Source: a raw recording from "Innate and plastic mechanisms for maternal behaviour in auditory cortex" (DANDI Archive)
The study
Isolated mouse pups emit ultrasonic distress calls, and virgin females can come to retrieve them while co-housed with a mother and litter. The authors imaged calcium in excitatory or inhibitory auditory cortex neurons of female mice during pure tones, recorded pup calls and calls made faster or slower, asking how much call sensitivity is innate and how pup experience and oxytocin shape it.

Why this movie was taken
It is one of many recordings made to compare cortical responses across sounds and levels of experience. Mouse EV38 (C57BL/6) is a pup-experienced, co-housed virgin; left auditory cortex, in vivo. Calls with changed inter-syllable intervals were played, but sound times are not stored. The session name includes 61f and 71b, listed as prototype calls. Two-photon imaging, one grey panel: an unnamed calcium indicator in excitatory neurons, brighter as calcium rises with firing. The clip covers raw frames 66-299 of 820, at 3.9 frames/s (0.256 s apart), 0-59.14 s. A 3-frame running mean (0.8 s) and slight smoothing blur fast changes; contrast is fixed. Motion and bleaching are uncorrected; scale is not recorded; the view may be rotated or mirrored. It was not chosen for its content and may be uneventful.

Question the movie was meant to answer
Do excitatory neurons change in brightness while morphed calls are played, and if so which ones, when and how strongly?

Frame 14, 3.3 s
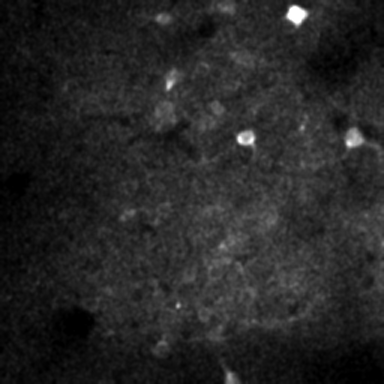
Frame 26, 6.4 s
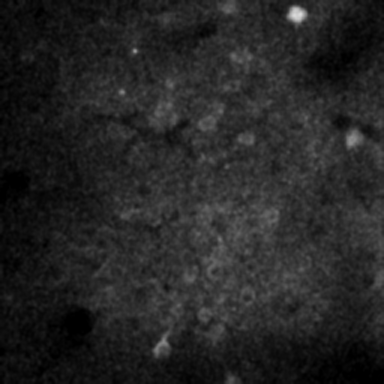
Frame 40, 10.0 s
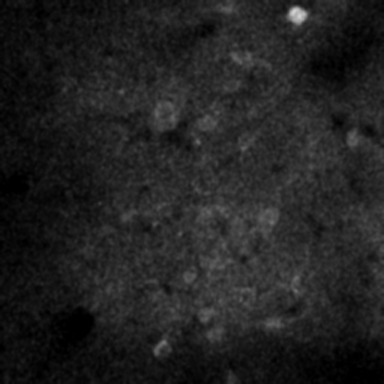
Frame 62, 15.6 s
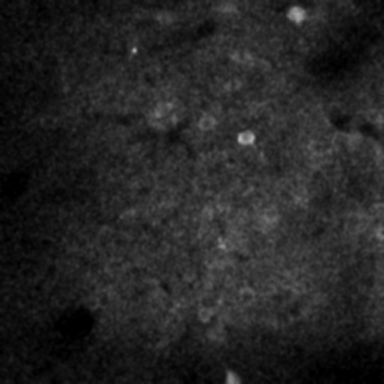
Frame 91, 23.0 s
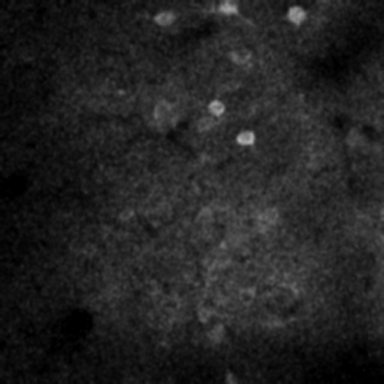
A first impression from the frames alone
A two-step order, edge group first and trio second, appears near 2-3 s and again near 53-55 s. Seen: at 1.6-2.3 s the filled upper soma, the bottom-edge soma and the neurite spot rise, and the trio follows at about 2.9 s. Near the end the filled upper soma saturates at 53.0 s, the spot peaks at 54.0 s, the bottom-edge soma rises by about 54.3 s, and the same trio rises at about 54.8 s. The elongated soma has no other comparably strong event. The notes stress the trio's coincidence. The additional point is that its likely predecessors are also shared, so an ordered sequence may repeat rather than only a synchronous set. The fit is imperfect: the vessel-side soma already begins to rise at 52.4-52.8 s, the lag of the upper soma differs, and extra cells join the second time. At 13 s the edge group fires and only the central ring cell follows, more slowly. Inference: either a recurrent local sequence or two sounds close together, each driving its own cells. Two occurrences cannot separate these from chance.

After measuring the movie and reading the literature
Cells that flash together, order not established
In one mouse's auditory cortex three nerve cells brightened together twice, each time after the same three neighbouring sites, but the delays differed and those neighbours predicted the trio no better than other active cells could by chance, so only a loose pairing of two of the cells stands up.

Two tests that this claim needs could not be run: onset prediction over all 820 raw frames, and alignment to the sounds. A third came out against it: when the choice among 14 cells is allowed for, the edge sites lead the trio no better than chance (p = 0.48).

The first reader saw three cells in the auditory cortex of a pup-experienced virgin mouse brighten together twice, each time after three other sites. These are real calcium signals: drift is at most 0.4 px, and cells rise and decay separately. In the first event the edge sites rise within 0.25 s of each other and the trio follows about 1.1 s later. In the second the edge sites spread over 1.5 s, with leads from 2.0 s down to 0.4-0.5 s. Frame averaging would give group gaps of only about 0.16 s, so most of the lead is real, though the bottom soma's lead in the second event is barely beyond blur.

The coarse order therefore holds in 2 of 2 events, but its timing does not repeat. At 13 s the edge sites fire and two of the trio stay silent, although the ring does rise again just after them. Evidence on chance is split: a label swap gives p = 0.011, rigid shifts 0.009-0.018, cross-correlation 0.09. The cells were picked after looking.

A recording of the same cells during tones is a separate test. The elongated and ring somata again fire within 1 s of each other, making 3 of 3 large elongated-soma events, but the elongated soma leads by 0.76 s, the vessel soma hardly responds, and the spot fires afterwards. The upper and bottom somata were already fading as that clip began, so their order is unknown. Small elongated-soma rises mostly lack the ring: at the lowest threshold 3 of 9 have it.

What is left is a loose pair with changing partners in one mouse. Its cause is untested. The two events lie about five 40-frame intervals apart, which would suit a sound schedule, but phase-locking failed a burst-preserving null.

The nearest work that I opened shows recurring ensembles with stable and flexible members in visual cortex; repeated sounds are known to recruit varying ensembles in mouse auditory cortex. The source paper could not be read; its abstract concerns tuning, not order. This is one more example of a known kind, of low interest.

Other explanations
(1) Repeated sounds recruiting overlapping cells, as a contributor (not exclusive); about 0.5. For: trio events are 202-203 frames apart, about 5 x 40.5; raw lengths 820, 1220, 2020 would fit 40-frame trials plus 20 frames (inference); several hand-scored cells share a phase. Against: population locking at 40 frames fails a burst-preserving null (main p = 0.078, others 0.15-0.73, pooled 0.14), best pooled period is about 42, and phases disagree between movies.

(2) Fixed local sequence, edge cells driving the trio; about 0.1. For: gross order 2 of 2; the ring also rises after the edge group at 13.6 s; U leads ring 3 of 4 (p = 0.012 uncorrected); U and B may have preceded the pair in rec_15980566. Against: the 13 s miss of two trio cells, variable lags, spot after the pair in rec_15980566, family-wise p = 0.48. Lags of 0.5-2 s are long for direct synaptic drive (established knowledge).

(3) Chance for everything, including the pair; about 0.2. For: few events, cells chosen after looking. Against: the pair's repeat in a separate recording (about 3% chance).

(4) Motion, focus, display or averaging artefact; below 0.03. Drift 0.4 px or less; lags exceed simulated blur.

(5) Movement or arousal: untestable, no behavioural data.

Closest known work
Nearest, opened in passages: PMC8376248 (Perez-Ortega 2021): co-active ensembles in mouse visual cortex recur in spontaneous and evoked activity, with stable and flexible members. Same: a core with variable partners in two-photon data. Differs: visual cortex, many cells, weeks; membership, not order. Left as new: only one example pair in auditory cortex.

PMC12685297 (Kang 2025, passages read): repeated identical sounds recruit differing ensembles in mouse auditory cortex. Same area and method; no test of order.

PMC3689151 (Matsumoto 2013, passages read): repeating spike sequences above a label-swap null, about 2.1 repeats each. Differs: hippocampal CA3 ex vivo, millisecond timing.

PMC6737089 (neuronal avalanches in mouse A1, abstract only): clustered population activity.

PMC8387235 (passages read): same research field, cites the source; no sequence analysis in those passages.

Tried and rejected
Could not be run: onset prediction over all 820 raw frames, and alignment to sound times.

40-frame trial clock: beat independent cell shifts in several movies but not a block-preserving null; not claimed.

Independent-shift p values for the edge group (0.0003-0.0005) ignore the group's own synchrony; not used.

Automated count of repeated orderings (8 against 1.4 expected): spots can split one cell; given less weight.

My first reading that B follows the pair in rec_15980566: narrowed, because B's trace falls from 319 to 142 at the clip start and may be the tail of an earlier event. The a check counts of B, U or TL "before" the pair there are affected by the clip edge and time wrap-around, and are not used either way.

My first reading that the inner edge order is scrambled: dropped, because event 1 spread lies within blur. "3 of 3" holds only for large events.

